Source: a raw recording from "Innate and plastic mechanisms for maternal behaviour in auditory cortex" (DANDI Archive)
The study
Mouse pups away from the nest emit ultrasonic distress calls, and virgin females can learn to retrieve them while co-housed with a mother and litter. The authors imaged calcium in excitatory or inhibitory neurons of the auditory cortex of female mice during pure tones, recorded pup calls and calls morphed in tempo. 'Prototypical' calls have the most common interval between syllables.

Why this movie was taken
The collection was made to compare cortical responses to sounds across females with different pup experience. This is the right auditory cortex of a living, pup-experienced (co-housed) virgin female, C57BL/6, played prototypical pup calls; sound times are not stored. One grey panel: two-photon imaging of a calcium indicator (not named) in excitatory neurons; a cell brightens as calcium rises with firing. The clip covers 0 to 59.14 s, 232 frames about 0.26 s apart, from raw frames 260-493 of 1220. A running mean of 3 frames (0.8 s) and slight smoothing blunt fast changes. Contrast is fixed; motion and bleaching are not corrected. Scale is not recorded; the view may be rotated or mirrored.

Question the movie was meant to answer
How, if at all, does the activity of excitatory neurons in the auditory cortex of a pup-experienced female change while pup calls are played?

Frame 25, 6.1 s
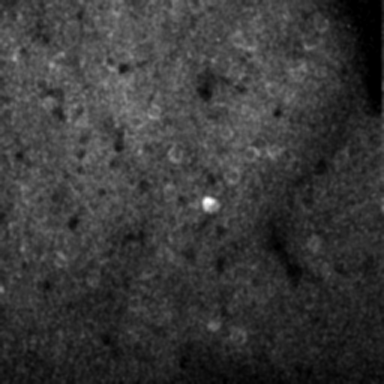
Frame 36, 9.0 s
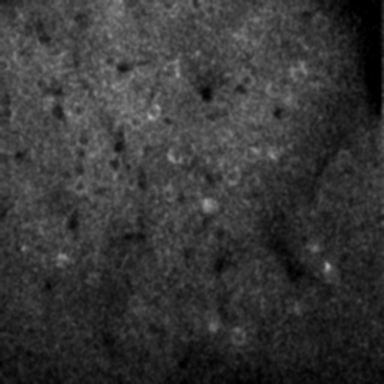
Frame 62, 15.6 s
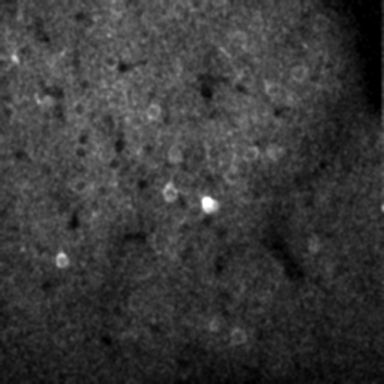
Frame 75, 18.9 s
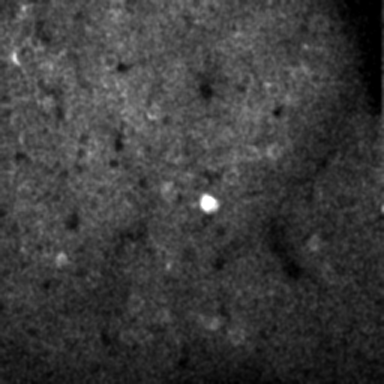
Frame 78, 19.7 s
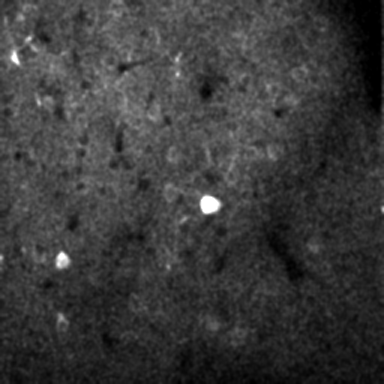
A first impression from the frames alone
A widely separated set of excitatory structures fires together again and again. Seen: the four structures rise within about half a second of each other near 2.3, 15.6, 19.5, 43.5 and most strongly 52.5 s, while most other somata and the fixed rings hardly change. Notes on this clip report correlations far above time-shifted controls. Inference: a recurring cortical ensemble driven by shared input or recurrent connections. Whether a pup call triggers it is unknown, because sound times are absent. Recurring ensembles are known in cortex, so the interest lies in the membership and in a possible link to calls.

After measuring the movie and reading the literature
Distant cortical neurons repeatedly brighten together; fourth is doubtful
In a mouse's hearing cortex three widely separated cells lit up together about four or five times in a minute, and two of them did so twice more in another recording of the same spot, but the fourth 'member' at the picture edge is probably a scanning artefact, and no link to pup calls could be tested.

First, what could not be tested: sound times, behaviour and a silent recording are missing, so the cause of these events is unknown, and the source paper could not be opened.

Most auditory cortical cells here are silent from second to second. The first reader listed four distant structures that brighten together. Three hold up in this clip.

A central neuron, a lower-left soma and a triangular upper-left body rise near 2.3, 15.6, 19.5, 43.5 and 52.5 s. Tissue moved at most 0.7 px. Their onset correlations are 0.76-0.88, against no more than 0.49 under any time shift, and remain 0.80-0.88 when the clipped central cell is read from its rim. Among 84 possible triples of active structures this one stands alone: 0.76, the next 0.17. Blind detection found 4 triple events, or 2 at a stricter threshold; at the strictest, only 1 of 2 coincide. The set is not all-or-none: the central cell rises alone at 6.1 s and the triangular body is missing at 24.5 s. Averaging over three frames hides firing order but did not create the match, which survives taking every third frame.

A recording during tempo-morphed calls shows the same field. The central and lower-left cells fired together at 2 of 2 central events (onset r=0.83). The triangular body joined at 0 of 2. So a pair repeated and the trio did not, in the single movie where this could be asked.

The far-edge spot is doubtful. It occupies the last few columns, close to the central cell's scan row. When the tissue lay 5.5 px further left, it stayed at the border. Its best match in two of two movies is the central cell's rim (0.91, 0.93). A scan-edge ghost is my reading, about 70%. Against it, the lower-left cell explains a little extra variance, the ratio to the central cell varies, no second ghost was found and one static test failed when masked.

Synchronous distant pairs exceed shifted chance in five of six movies, so this is common in the data. It is also known: the nearest paper opened describes coordinated ensembles recurring in spontaneous and evoked activity of rat auditory cortex (PMC6017807); mouse auditory ensembles (PMC6737089) and visual ensembles with a core and dropouts (PMC8376248) are close. What is left is one more instance: a pair in one mouse.

A weak 20-frame rhythm of onsets in this clip was absent from five of five others. Common tuning, arousal and recurrent connections all stay open.

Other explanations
1) Pup calls trigger the events in similarly tuned cells. FOR: calls were playing; 1220 and 2020 frames are multiples of 20; pooled onsets in the main clip are weakly phased at 20 frames (2.38, best of 52 periods scanned). AGAINST: no such phasing in 5 of 5 other movies (0.6-1.64). Read by eye, the trio's onsets show no common 20-frame phase. Deciding test, alignment to sound times, cannot be run. About 40%.
2) Arousal, movement or another state. FOR: ordinary in cortex, irregular timing. AGAINST: 5 of 8 other active structures do not join. No behaviour recorded, untested. About 35%.
3) Recurrent local ensemble without shared drive. Needs perturbation or fast sampling; untested. About 15%.
4) Motion, focus, bleaching, averaging. AGAINST: motion at most 0.7 px, rings flat, correlation survives decimation. Under 5%.
5) E is a real neuron cut by the border, or a process of C: about 30%. FOR: L adds to C's rim (explained variance 0.825 to 0.862 and 0.853 to 0.863); E/C ratio varies; other edge spots at rows 144 and 173 of rec_15980630 look like real cells, and edge transients in rec_15980634 have no clear partner; no second ghost found. AGAINST: pinned to the border while tissue moved 5.5 px, near C's row in 2 of 2 movies; L and T leave no edge mark on their rows.
6) C, L, T parts of one neuron: unlikely, separate soma-like bodies that can rise without one another.

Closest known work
NEAREST: PMC6017807 (opened at passages). Coordinated ensembles in rat primary auditory cortex, synchrony beyond shared receptive fields, about 72% matching between spontaneous and evoked epochs. Same: small recurring synchronous sets in auditory cortex that persist across conditions. Differs: electrodes, 10 ms bins, rat columns, no pup calls.
PMC6737089 (opened at passages): two-photon ensembles of pyramidal cells in mouse A1, spontaneous and tone-driven. Same animal, method, area; differs: ensembles defined by contiguous active frames, not fixed members.
PMC8376248 (opened at passages): mouse visual cortex ensembles that keep a core and lose members. Similar in form to C-L persisting without T; differs in area and in weeks-long scale.
PMC4697675 (opened): modelling abstract citing discrete local activity states in mouse auditory cortex.
PMC12685297 (opened at the abstract): co-tuned cells spatially intermingled.
PMC8387235 (opened at passages): same topic, photometry and single units; no ensembles in the passages read.
LEFT AS NEW: only this instance, one pair in one mouse, seen during both prototypical and morphed calls; no new principle.

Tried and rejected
Matching edge columns to interior columns first pointed at C's column (r=0.72); with C's rows masked it vanished, so it is not evidence for a retrace mechanism. A search for a second ghost failed: edge spots at rows 144 and 173 in rec_15980630 extend inward like real cells, and those in rec_15980634 had no bright partner. Stimulus-period search: 20 frames favoured in the main movie only. Same-field test of rec_15980634: no match. Threshold-5 event detection left one coincidence of two (p=0.069). C's rim missed the weaker 2 s event at threshold 3 that the whole soma shows.
RAW DATA HANDLING: the 3-frame (5-frame in rec_15980630) running mean and 0.256 s frames mean 'zero lag' only says within about one to two frames, and firing order is unknown; averaging broadens events but circular shifts share that broadening and decimation keeps the result. The excerpt is 232 of 1220 frames; frequency over the whole session is unknown.

